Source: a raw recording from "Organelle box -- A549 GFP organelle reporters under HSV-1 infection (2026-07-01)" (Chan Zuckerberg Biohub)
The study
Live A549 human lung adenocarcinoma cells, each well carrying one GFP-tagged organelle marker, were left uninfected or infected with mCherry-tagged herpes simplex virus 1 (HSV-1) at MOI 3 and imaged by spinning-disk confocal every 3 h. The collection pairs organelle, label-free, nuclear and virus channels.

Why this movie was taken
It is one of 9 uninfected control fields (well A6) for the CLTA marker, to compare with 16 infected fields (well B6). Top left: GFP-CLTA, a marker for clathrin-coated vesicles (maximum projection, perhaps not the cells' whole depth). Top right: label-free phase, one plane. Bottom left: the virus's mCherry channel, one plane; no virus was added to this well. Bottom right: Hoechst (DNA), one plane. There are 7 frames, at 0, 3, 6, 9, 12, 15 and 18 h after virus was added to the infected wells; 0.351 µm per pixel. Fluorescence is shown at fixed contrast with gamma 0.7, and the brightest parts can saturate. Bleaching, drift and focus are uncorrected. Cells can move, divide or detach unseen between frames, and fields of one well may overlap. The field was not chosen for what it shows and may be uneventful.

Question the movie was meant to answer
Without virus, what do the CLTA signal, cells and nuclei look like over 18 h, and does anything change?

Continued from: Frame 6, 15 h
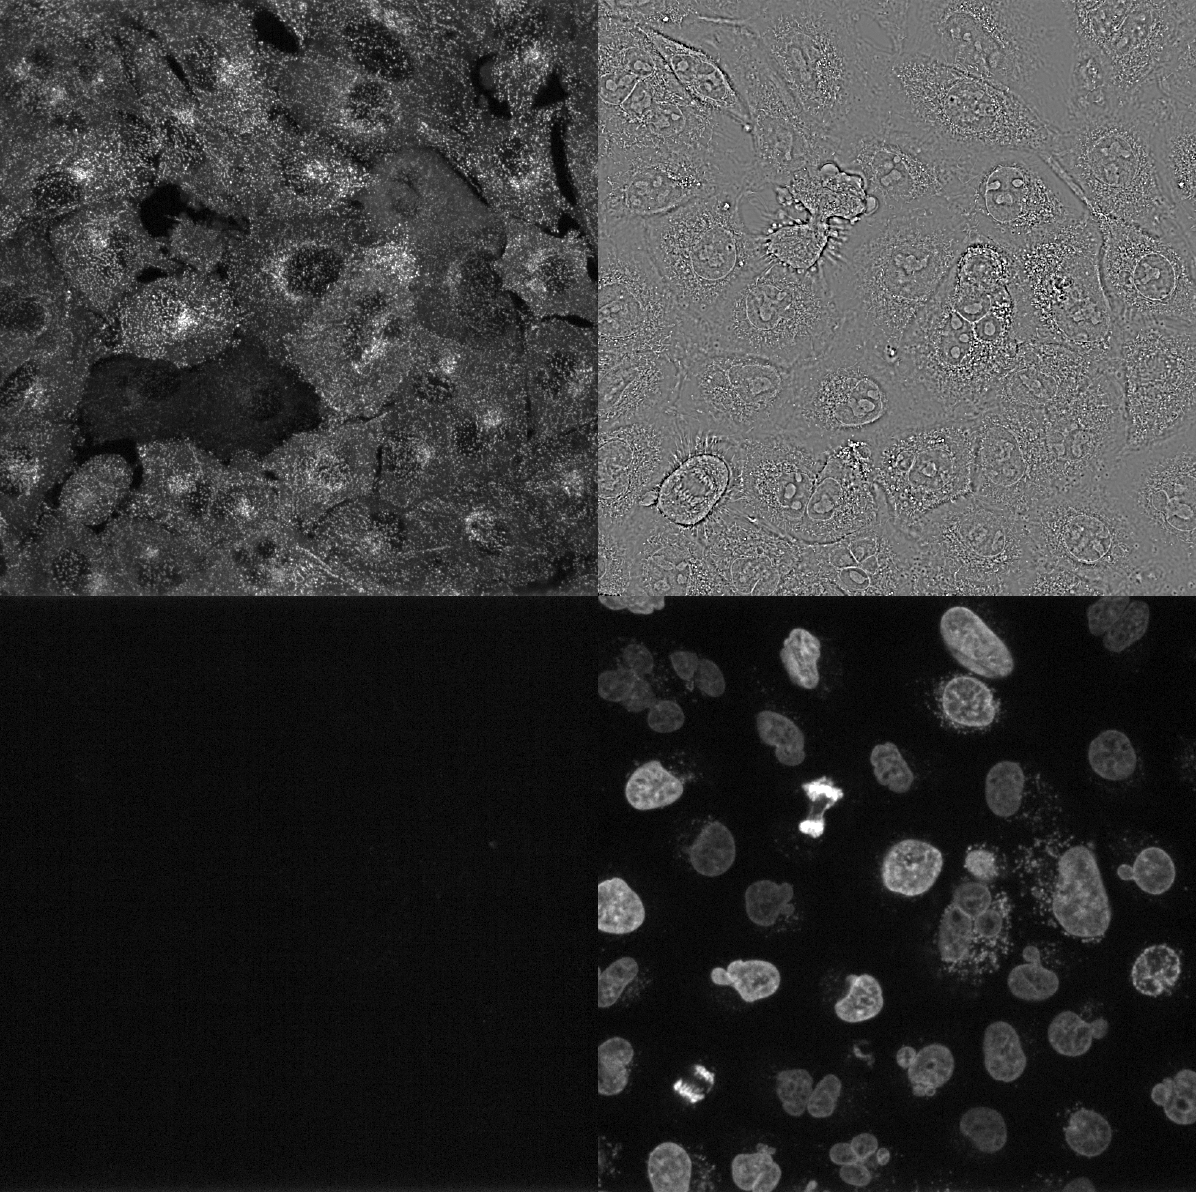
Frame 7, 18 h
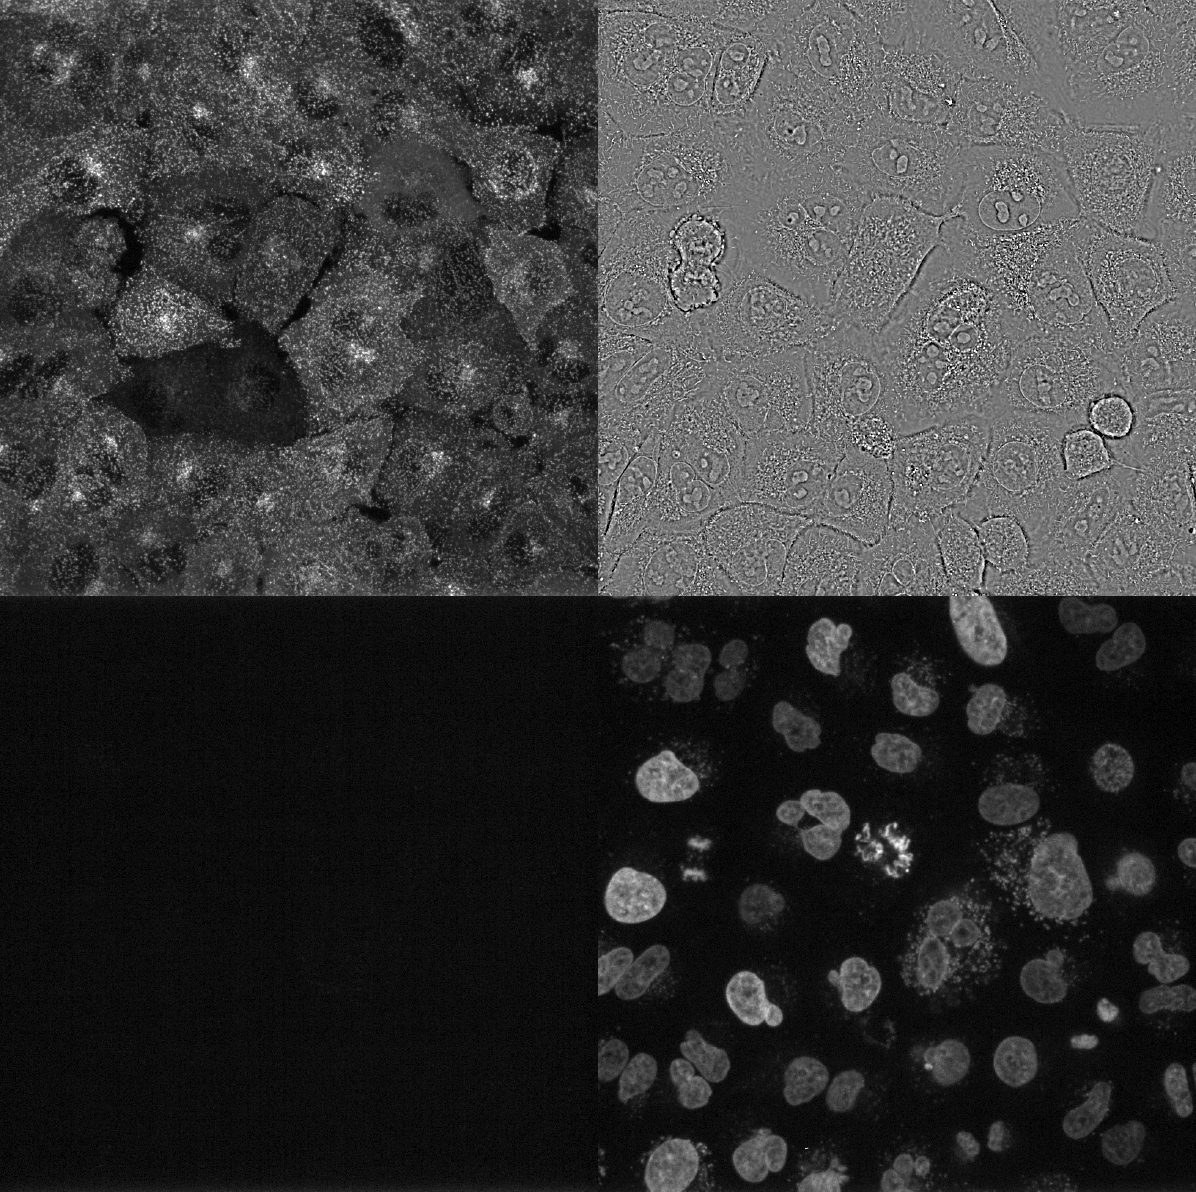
The uninfected sheet is in a burst of division. Both prophase candidates, the right-edge and upper cells, have probably divided: two interphase nuclei lie in each place. The lower anaphase cell has apparently re-spread as daughters with lobed nuclei. Two further pairs, one still round with compact chromatin, the other with small nuclei, are probably newer daughters. A cell near the left gap is cleaving between separated chromatin plates, and a central cell is in prometaphase, its chromosomes in an open ring. It remains fairly flat. Its CLTA is mostly scattered puncta, with a modest concentration among the chromosomes that could be residual membrane or the spindle pool of clathrin known from other cells (PMC13400153).

The bridged cell has re-flattened with two apposed nuclei and a satellite, still joined by a thin chromatin strand. No clear boundary separates them and one main CLTA patch is visible, so its furrow probably regressed, leaving one cell with doubled DNA; unresolved bridges can have this outcome (PMC8699595). Such failures could produce some of the multilobed nuclei here.

The compact granule-rich cell beside the multinucleate-looking cluster is no longer identifiable: its nucleus and its dense CLTA puncta are both gone from their place. It may have detached or been lost from the imaged depth.

Interphase clathrin organisation holds in most cells throughout the 18 h, apart from the diffuse upper-edge cell; the dim cells stay dim, and mCherry stays at background. Proliferation and nuclear irregularity are therefore this control's baseline.

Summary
These A549 cells keep clathrin traffic running while they migrate, close gaps and divide. In most interphase cells, GFP-CLTA marks puncta, which include coated pits and vesicles, and perinuclear patches that are probably TGN and endosomes. Both persist from 0 to 18 h. Single coated pits, which last about a minute in other cells (PMC2731173), could not be followed.

From 0 to 9 h, movement dominates. Two compact cells flatten by 6 h, separate groups meet, and a spindle-shaped cell probably crawls around the island at up to about 43 µm per hour, joining the sheet by 15 h.

A first division is inferred at 9 h, the two daughters each holding about half of the mother's Hoechst signal. One cell appears to enter mitosis at 12 h, anaphase and a bridged cleavage are visible at 15 h, and prometaphase, another cleavage and fresh daughter pairs at 18 h. CLTA patches weaken or disperse in the mitotic cells and reappear in probable daughters, fitting TGN and endosome disassembly and recovery. Nuclei rise from roughly 30 to nearly 60, partly through cells entering the field.

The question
Largely answered for this field. Without virus, CLTA puncta stay near 11 to 12 per 100 µm² of cell area and median cell signal changes by about a tenth at most; the brightest spots dim by nearly a fifth, which bleaching, dividing cells or cell shape could explain. The weakly labelled cells stay dim, and mCherry stays at background. What changes is the cells: cover rises from about 64% of the field at 0 h to 94% at 12 h and 99% at 15 h, and mitoses cluster at 15 and 18 h. Two other fields of this well also show dividing cells from 12 h. Nuclear Hoechst dims with time. Lobed nuclei and satellites are present at 0 h, so neither is specific to infection. Rounding and dispersed CLTA also occur in mitosis here. Three-hour sampling leaves coat dynamics unknown, and fields of one well cannot show well-to-well variation.

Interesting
1. Cytokinesis probably failed in one cell: at 15 h chromatin bridged its cleaving halves, and at 18 h two apposed nuclei and a satellite share one apparent cell. A left-edge binucleate cell at 12 h is replaced at 15 h by about six small nuclei with similar total Hoechst signal, perhaps the next, abnormal division of such a cell. Confidence is moderate for the first, low for the second. Imaging every few minutes with a membrane marker, with and without Hoechst or light, would test both and their cause.

2. Hoechst specks outside nuclei roughly double or more over 18 h, around a multinucleate-looking cluster and the large edge nucleus but also across the field, most steeply at 18 h. They could be dye accumulating in lysosomes, or mitochondrial DNA. The increase is fairly clear, its identity uncertain, and more cells and focus contribute. Co-imaging LAMP1 and a mitochondrial marker in z-stacks would decide.

3. One cell at the island's upper edge loses distinct CLTA puncta between 0 and 6 h and stays diffuse to 18 h, although its signal is not low. Its tagged light chain may be mostly unassembled, or its coat formation reduced. Confidence in the pattern is good, in the cause low. Heavy-chain staining and transferrin uptake would separate these.

4. A granule-rich cell contracted by 6 h beside the multinucleate-looking cluster, and its nucleus and CLTA puncta could no longer be found at 18 h. It may have detached, been engulfed or left the imaged depth. Confidence in the disappearance is moderate. A full-depth stack with a viability dye would tell.

